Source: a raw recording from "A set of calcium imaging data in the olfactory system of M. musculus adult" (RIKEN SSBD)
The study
In vivo two-photon GCaMP imaging (Olympus FV1000) of the adult mouse olfactory system, from sensory neurons to mitral/tufted cells, comparing activity during nasal airflow (natural breathing, artificial sniffing or continuous flow) and during odors at several dilutions.

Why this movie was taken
It is one trial of a series with benzaldehyde or valeraldehyde under periodic or continuous airflow; it was not chosen for what it shows. Here: benzaldehyde 1:100, periodic airflow, one artificial sniff per 0.6 s (inferred from labels and the series' signals). The structures are inferred to be mitral/tufted cell dendrites in glomeruli; GCaMP variant not recorded. Both panels show the same 509 x 24 µm strip, 0.66 µm per pixel. Top: gray fluorescence, fixed contrast, lightly smoothed. Bottom: dF/F against the mean of 47-52 s, 4 µm blur: black no change, red +30%, yellow +80%, white +150% or more, blue -25%, cyan -50%. 207 frames, 0.106 s apart, each the mean of 3 scans, covering 47.0-68.8 s of a 76 s recording. Odor onset is not recorded; about 54 s is inferred from other sampled trials, and offset is unknown. No motion, bleaching or detector-offset correction, so brain movement or drift can mimic signal changes.

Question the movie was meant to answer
Does calcium signal in this strip change around odor presentation under periodic airflow, and if so where, when and in which direction?

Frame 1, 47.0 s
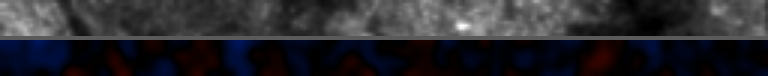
The strip probably crosses several glomeruli of the olfactory bulb, where axons from sensory neurons sharing one odorant receptor converge on the apical dendrite tufts of mitral and tufted cells. Inhaled odorant opens channels in the sensory cilia, the axons release glutamate, and the tufts depolarize and admit calcium, which GCaMP reports as brighter fluorescence. Periglomerular and other local interneurons inhibit both the axon terminals and the tufts, so calcium can also fall. Airflow matters in its own right: it delivers odorant in pulses, and in other work many sensory neurons also respond to the pressure of the air. The experiment asks which glomeruli benzaldehyde drives or suppresses on top of a sniff every 0.6 s.

At present the tissue is in its pre-odor state, with air pulses probably already arriving. Resting GCaMP signal is uneven: brighter, finely textured neuropil, probably tufts, alternates with dim gaps that could be blood vessels or less labelled tissue, and one small, very bright spot may be a cell body or a densely labelled process. Calcium sits near its baseline mean, with only weak, scattered rises and dips that match no whole glomerulus. These could be sniff-locked activity, noise or slight brain movement; one frame cannot separate them.

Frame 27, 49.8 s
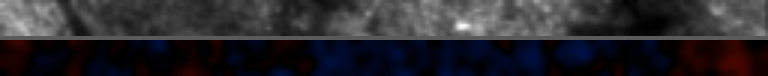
The tissue is still in its pre-odor state, but its calcium already cycles with the air pulses. In the neuropil at the end of the strip, beyond the broad dim gap, GCaMP signal swings about 4% either side of baseline and peaks near 47.4, 48.0, 48.6, 49.1 and 49.8 s, once per 0.6 s sniff. The large central neuropil swings about 3% at the same rate but roughly half a cycle away, so one is high when the other is low. The dimmer neuropil between the oblique gap and the center swings only about 1%.

A patch rising and falling together is what a glomerulus would do if its tufts shared input from one receptor type. Air pulses probably supply that input through pressure-sensitive sensory neurons; in other work, artificial sniffing or steady flow activated sensory axons in about half of glomeruli and mitral cell dendrites in about 80% [PMC13116878]. The opposite phase at the end could reflect a different input latency or local inhibition. Slight tissue movement could also give opposing changes, but the resting anatomy holds its place.

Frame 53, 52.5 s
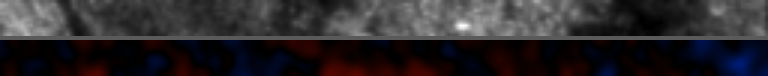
Before odor, the strip keeps cycling with the air pulses and does not change state. The end neuropil peaks near 50.4, 51.0, 51.6 and 52.2 s, while the central neuropil peaks near 50.8, 51.3, 52.0 and 52.5 s, about half a cycle away. The neuropil across the oblique gap also follows each pulse, slightly later than the center, and the dimmer compartment beside it hardly takes part.

Pressure-sensitive sensory neurons probably drive each cycle, with glomeruli peaking at different phases through input latency or local inhibition. Benzaldehyde and valeraldehyde trials of this series with continuous airflow lack the cycle before odor, which argues that sniff-like pulses, rather than heartbeat, cause it. Rhythmic tissue movement is a weaker rival: landmarks shift by far less than a micrometer, and each patch changes in one phase across its bright and dim parts. A small focus shift with each pulse is not excluded. At 52.5 s the central rise is within this pre-odor range, so nothing yet points to benzaldehyde.

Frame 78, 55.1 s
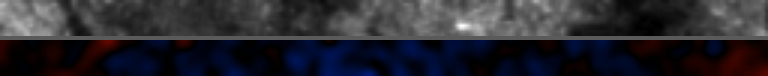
The tissue is still cycling with the air pulses, and no glomerulus clearly responds to benzaldehyde, although the inferred onset near 54 s has passed. The end neuropil peaks near 52.8, 53.4, 54.0, 54.6 and 55.1 s, still once per sniff, so air-driven input continues unchanged.

Central calcium peaks near 53.2, 53.8, 54.4 and 54.9 s and dips between, to about 3-5% below baseline in every cycle. The dips at 54.1 and 54.6 s are slightly deeper than earlier ones, but by 55.1 s the dip is back to 3%, so there is no lasting fall that would suggest odor-recruited inhibition. The delay is unsurprising, since odor must first travel through the tubing and nose. At 55.1 s, a thin raised band follows the oblique dim gap, so slight tissue movement may add to the changes there.

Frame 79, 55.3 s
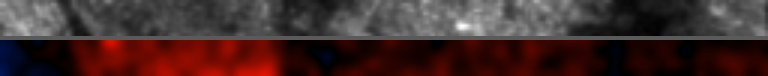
A compartment of dimmer neuropil has now switched on abruptly, in what is probably the first benzaldehyde response in the strip. Between the oblique dim gap and the next gap before the central neuropil, GCaMP signal goes from about 2% below baseline to about 16% above it in 0.1 s, more than ten times its earlier cycling. The rise fills about 140 µm and stops at both gaps, as expected if one large glomerulus, or two neighbors, received synchronous input. An odor-laden air pulse probably made sensory axons release glutamate onto the tufts, opening calcium routes through receptors and voltage-gated channels.

The central neuropil goes from 3% below baseline to 6% above, when its air cycle should be near a low, so it may be joining already. The end neuropil rises to 5% and the neuropil across the oblique gap falls slightly, both within their usual cycle. That selectivity, with the anatomy in place, argues against movement as the main cause. Persistence or repetition with later sniffs would strengthen the odor reading.

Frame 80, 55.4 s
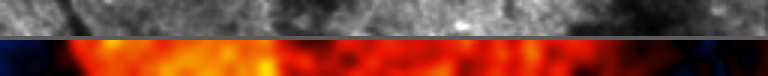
The benzaldehyde response now fills both compartments. GCaMP signal in the first compartment reaches about 50% above baseline, and the large central neuropil jumps from 6% to about 30%. Both were already rising at 55.3 s, and each passes half of its first peak at nearly the same moment, within about 0.03 s. The center crossed the visible range later mainly because its rise is smaller, so the apparent spread is no sign of signal passing from one glomerulus to the other. The same odor-laden air pulse probably reached both sets of sensory neurons together.

The gap between the compartments rises too, perhaps from dendrites and a cell within it or from out-of-focus light from active tufts. The neuropil across the oblique gap stays slightly below baseline, and the end neuropil slips back to baseline. With landmarks in place, these nonresponding flanks argue against a strip-wide focus shift and suggest that odor input is driving only some glomeruli.

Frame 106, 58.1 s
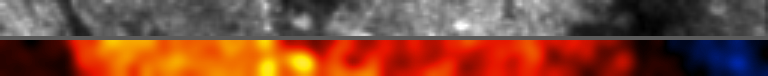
Benzaldehyde input has settled into a sustained response that follows every air pulse. In the first compartment GCaMP signal swings between about 42 and 72% above baseline, peaking at 55.6, 56.1, 56.7, 57.3 and 57.9 s, as if each odor pulse adds calcium before signal from the last has decayed. The central neuropil follows in step, peaking at about 50% by 56.0 s and then swinging between about 25 and 41%. Both are strongest at 56.0-56.1 s and weaken afterward, the center sooner, which suggests early adaptation or recruited inhibition.

In the gap between them, a round body 10-14 µm wide brightens from about 32% at 55.4 s to 87% by 56.1 s, then rises and falls between about 66 and 97%. It is probably the soma of a juxtaglomerular cell, perhaps an external tufted cell; its swings are small for its size, as expected where calcium clears between pulses less completely than in thin dendrites.

The end neuropil responds in the opposite way. Its air-driven cycling nearly stops after 55.5 s, and its mean sinks to about 5% and then 8-9% below baseline. Interneuron-mediated inhibition from driven glomeruli could do both, though local drift remains possible. Across the oblique gap, neuropil rises by up to 11% with each pulse, peaking slightly later, so it may get weak odor drive.

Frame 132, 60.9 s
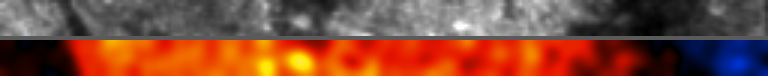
Benzaldehyde still drives both compartments with each air pulse, but the response is adapting. In the first compartment successive peaks fall from 62% above baseline at 58.5 s to 59, 55 and 53% at 60.3 s, with the troughs falling from 43 to 35%. The central neuropil peaks in step, a few hundredths of a second earlier, but declines little, from about 40 to 36%, most of its loss having come in the first second. In other work, habituation of glomerular calcium after a 30 s odor came mostly from adaptation of the sensory neurons [PMC4585128]; presynaptic inhibition, or less odor reaching the nose, could also explain the decline here.

The presumed juxtaglomerular soma follows the same pulses, peaking near 97% at 58.5 s and about 90% by 60.3 s, but never drops as far as the neuropil.

The end neuropil stays low whatever the sniff phase, sinking gradually from about 9 to 11% below baseline, with one spot near 18%. Its loss of cycling fits sustained inhibition of the air-driven input; drift alone would not explain that. Across the oblique gap, neuropil still follows each pulse, rising about 6-7% and falling back to baseline.

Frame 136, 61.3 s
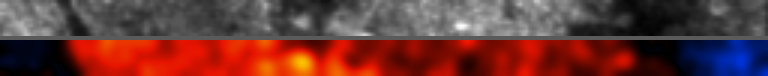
Calcium is clearing between air pulses, and it falls in the central neuropil slightly first. That neuropil starts dropping by 61.1 s, from about 36% to 18% above baseline at 61.3 s. The first compartment holds near 45-48% until 61.1 s, then falls to about 30%. The center also peaks slightly earlier within each odor pulse, so its lead probably reflects faster input or faster clearance there.

Both compartments are now below every earlier trough of the response; three sniffs earlier, at 59.5 s, the first was near 38% and the center near 26%. Adaptation could deepen the trough this way, and odor ending would look the same, so the next pulse should help separate them.

The presumed juxtaglomerular soma keeps about 63%, and a fainter round body beyond the central neuropil holds near 25% while its neighbor fades, perhaps another soma. The end neuropil is at its lowest, about 14% below baseline, consistent with continuing inhibition or drift.

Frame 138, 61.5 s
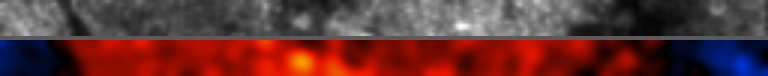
The expected odor pulse has not arrived: the first compartment keeps losing calcium when it should be rising again. Its GCaMP signal drops from about 30% to 21% above baseline in 0.2 s, roughly evenly across its width, its lowest level since the response began. At the same point after earlier troughs it had already climbed about 10%. So steep a fall suggests that receptor input has paused and that pumps and exchangers are clearing calcium from the dendrites. The central neuropil holds near 17-19%, so the two compartments converge; its pause could be a weak pulse or its own air-driven cycle.

The presumed soma slips from about 63% to 55%. Neuropil across the oblique gap dips to about 4% below baseline, below the troughs it reached during odor, while the end neuropil stays suppressed, about 11% below. Odor ending now looks more likely than gradual adaptation, though one missing rise cannot settle it.

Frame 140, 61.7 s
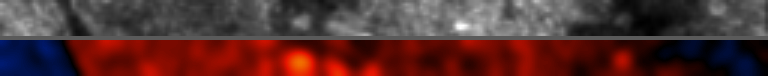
Benzaldehyde drive is probably ending: the excited neuropil keeps losing calcium while the suppressed end neuropil recovers. The first compartment falls from about 21% to 17% above baseline, more slowly than before, and the central neuropil drops from 19% to 13%. More than one sniff period after the last pulse peaked, at 61.0 s, no new odor-driven rise has appeared, which favors odor offset over gradual adaptation, though a late or weak pulse remains possible.

The end neuropil climbs within 0.2 s from about 11% below baseline to only 3% below, above the range it held through the odor. Local interneurons may be releasing it as their excitatory drive fades; slow drift would not reverse so abruptly. Part of this rise may be the air-driven peak that had been absent during odor.

The presumed soma slips to about 46%, falling along with the neuropil. Neuropil across the oblique gap dips slightly further, to about 7% below baseline, so recovery is not uniform.

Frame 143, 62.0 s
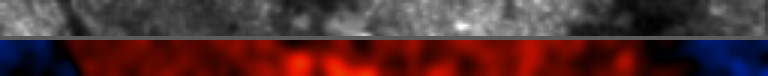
With more than one and a half sniff periods now passed since the last odor peak and no new odor-driven rise, benzaldehyde drive has probably stopped. The first compartment eases from about 17% to 12% above baseline, while the central neuropil levels off near 11-15%, with a slight upturn within its pre-odor cycling. This slow tail suggests residual calcium, or GCaMP's own slow unbinding, after the steep clearance.

The presumed juxtaglomerular soma drops from about 45% at 61.8 s to 33% by 62.0 s. Since 61.1 s it has lost about 60% of its rise and the first compartment about 73%, so its clearance is only modestly slower; it stays brighter mainly because it started higher.

The end neuropil sinks back from 3% to 8% below baseline, so the peak at 61.7 s was not a full return to baseline. It is still higher than during odor, and a swing of this size looks like its air-driven cycle returning as inhibition lifts. Across the oblique gap, neuropil recovers from about 7 to 4% below baseline. Slight movement remains possible.

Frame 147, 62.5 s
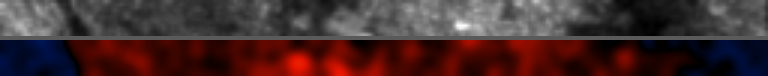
The bulb is winding down from benzaldehyde. More than two sniff periods have passed since calcium began to fall, and no pulse has re-driven the first compartment, which eases to about 8% above baseline. The central neuropil rises slightly to about 17% at 62.1-62.2 s, then falls to about 10%. The first compartment does not share this small bump, and its size matches pre-odor cycling, so it is probably air-driven input on a residual calcium tail rather than renewed odor drive.

The presumed juxtaglomerular soma declines from about 38% to 30%, and the fainter body beyond the central neuropil also stays slightly above its surroundings, at about 13%. Both fade slowly now, close to the pace of the neuropil.

The end neuropil sinks to about 9% below baseline at 62.1 s, then returns to about 3% below. Its low coincides with the central bump, the opposing phases seen before odor, so this is probably one air-driven cycle rather than gradual release from inhibition. Neuropil across the oblique gap only fluctuates just below baseline.

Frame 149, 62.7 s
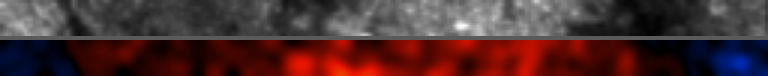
The bulb is returning to air-driven cycling on top of a fading odor response. Calcium in the central neuropil rises again, from about 10% to 16% above baseline, mostly in the last 0.1 s, while the end neuropil sinks from about 3% to 8% below it. The central rise comes roughly one sniff after the bump at 62.2 s, and the end neuropil's dip comes about as long after its low at 62.1 s. That timing favors pressure-driven input with opposing local phases, much as before odor. The end neuropil's average still sits below baseline.

The first compartment does not join the rise and eases to about 6%, so renewed benzaldehyde drive is unlikely. The presumed juxtaglomerular soma stays near 30%, while neuropil beside it, at the central compartment's near edge, reaches similar levels, perhaps because residual calcium there adds to the new input.

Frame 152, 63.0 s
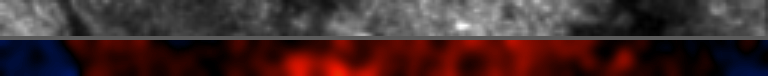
The bulb goes through another air-driven swing while the benzaldehyde response keeps fading. The end neuropil climbs from about 8% below baseline to within 2% of it by 63.0 s, and central calcium slips from a peak of 18% to 12% above. The same exchange followed the 62.1-62.2 s extremes about one sniff earlier, which supports sniff-locked input with opposing phases. Neuropil across the oblique gap nears baseline by 62.8 s, then dips evenly to about 4% below, probably its own phase of the cycle, though slight movement could contribute.

The first compartment falls to about 4%, with patches at baseline, so its odor-driven calcium is nearly cleared. The presumed juxtaglomerular soma remains near 24% and the adjacent neuropil is also raised, the slowest part to recover.

Within the central neuropil, a small area around the very bright spot is less raised than its surroundings, about 7% against 12%. The same area brightened by more than a quarter during odor, so it is not saturated; it probably holds bright, less odor-driven material.

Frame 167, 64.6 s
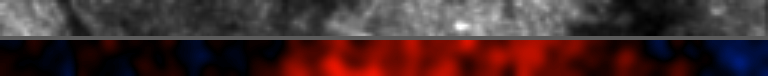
The first compartment has finished clearing its odor-driven calcium, yet the central neuropil has not: they separate into two states. The first compartment fluctuates around baseline from about 63.5 s, while central calcium swings between roughly 10% and 17% above it, without a net decline. A simple residual tail, as I proposed, now fits poorly, since the more strongly driven compartment should have cleared last. Lingering weak benzaldehyde input, reduced inhibition or persistent mitral/tufted firing could hold the central level up; slow focus drift is another possibility.

The central neuropil is higher at 63.3, 63.9 and 64.6 s and lower at 63.1, 63.7 and 64.3 s, and neuropil across the oblique gap dips at 63.1, 63.7 and 64.3 s. That spacing is one sniff, as air-driven input would give. The first compartment, which hardly cycled before odor, shows no such rhythm.

The end neuropil cycles between about 2 and 8% below baseline, roughly half its deficit late in the odor, so some inhibition or drift may remain. The presumed soma eases only slightly, from about 24% to 15-20%.

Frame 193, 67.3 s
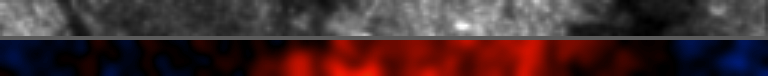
The bulb has settled into a new steady state rather than finishing its recovery. Central calcium dips to about 11% above baseline at 65.5 s and is back at 15-18% from 66.3 to 67.3 s, with no net decline about six seconds after benzaldehyde drive seemed to stop. The presumed juxtaglomerular soma also holds near 14-23%, so slow clearance can't account for this plateau. The raised patches are the ones benzaldehyde drove most within the central neuropil, as persistent mitral/tufted firing or reduced inhibition would predict. Slow focus drift is not excluded, but it would have to favor odor-driven structures and spare the first compartment.

The first compartment stays around baseline, with no renewed odor drive. Neuropil across the oblique gap dips at 64.9, 65.5, 66.0, 66.7 and 67.2 s, once per sniff, so air-driven input continues. The end neuropil keeps cycling between about 1 and 9% below baseline, responsive but still slightly held down.

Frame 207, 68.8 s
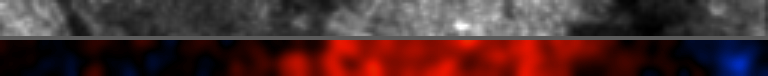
The bulb stays in its post-odor state: air-driven cycling continues at the flanks, and nothing suggests new benzaldehyde drive. The end neuropil is lowest near 67.4, 68.1 and 68.7-68.8 s and closer to baseline at 67.7 and 68.3 s. Spacing near 0.6 s again fits one swing per sniff. Neuropil across the oblique gap also cycles, now around baseline, while the first compartment stays near it.

Central calcium is about 16-21% above baseline, slightly higher than three or four seconds ago, and the presumed juxtaglomerular soma is near 22%. A slow climb is not what clearance gives; persistent or rebounding mitral/tufted activity could produce it, and so could slow focus drift. A small spot in the end neuropil swings between about 6 and 16% below baseline. It also had the largest air-driven swings before odor and the deepest fall during it, so it is probably a strongly air-driven structure still partly suppressed, although a structure sensitive to focus could look the same.

Overall, benzaldehyde probably drove two neighboring compartments from about 55.2 to 61.1 s, with early, partly reversible suppression at the end neuropil.

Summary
Odorant receptor neurons converge on glomeruli, where glutamate depolarizes mitral/tufted dendrites and admits calcium, while local interneurons inhibit both partners. GCaMP reports the calcium. From 47.0 to 55.1 s, calcium cycled weakly once per 0.6 s sniff, by about 3-4% in the end, central and oblique-gap neuropil and 1% in the first compartment, with the end about half a cycle from the center. At 55.3 s, the first compartment, between the oblique gap and the next gap, reached 16% above baseline and the center 6%; by 55.4 s they were at 50% and 30%. Both then followed each air pulse until about 61 s. The first compartment's peaks fell steadily from 72 to 48%, the center's from 51 to about 36%. A round body between them, probably a juxtaglomerular soma, approached 100%. The end neuropil lost its cycling and sank to about 10% below baseline. From 61.1 s calcium cleared without another odor pulse, probably because odor ended, and the end rose abruptly to 3% below at 61.7 s, then resumed cycling near 5% below. The first compartment was back at baseline by about 63.5 s, while the center stayed 10-21% above it until 68.8 s.

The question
Largely answered for this strip. Calcium changes about one second after the inferred odor onset: it rises in the first compartment and the center at nearly the same time (55.3 s), stays high until about 61 s, then falls steeply (61.5 s). Sharp edges, steady anatomy and separate behavior across the oblique gap argue against movement as the cause. In the end neuropil calcium falls. A repeat benzaldehyde trial of a closely matching field shows the same two rises, about six seconds long, the same end suppression with abrupt release, and the same late central plateau, so one-off drift is an unlikely explanation for any of them. Trials with continuous airflow lack the pre-odor cycling, which ties it to the air pulses. The late plateau and small end deficit (68.8 s) remain less certain, because movement or focus change tied to each trial could repeat. With no recorded odor times or odor-free trial, the link to benzaldehyde rests on timing and repetition. Glomerular boundaries and cell types are inferred.

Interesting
1. The end neuropil falls and stops cycling while its neighbors are excited, suggesting lateral inhibition of air-driven input. In other work, olfactory nerve input to one glomerulus engages short-axon-cell circuits that reach distant glomeruli [PMC6565375], though strong lateral inhibition of mitral/tufted cells was scarce [PMC6367436]. Confidence is moderate: the fall grows within seconds, reverses at odor offset and repeats. Local GABA receptor block or silencing of periglomerular or short-axon cells would test whether it is synaptic.

2. The strongly driven compartment clears, while the weaker central one stays raised and even climbs slightly for over seven seconds. Its raised patches are those the odor drove most, and other benzaldehyde trials show a similar plateau, so persistent mitral/tufted activity or reduced inhibition is plausible. A focus change is not excluded. A calcium-insensitive second fluorophore and odor-free trials would test this.

3. The first compartment hardly follows air alone but responds most strongly to odor in this trial, then weakens by about a third over five seconds, while the center loses much of its decline in the first second. Their receptors may differ in pressure sensitivity and adaptation. Confidence is moderate for the time courses and low for the cause; imaging sensory axons in the same glomeruli would separate receptor adaptation from bulb inhibition.

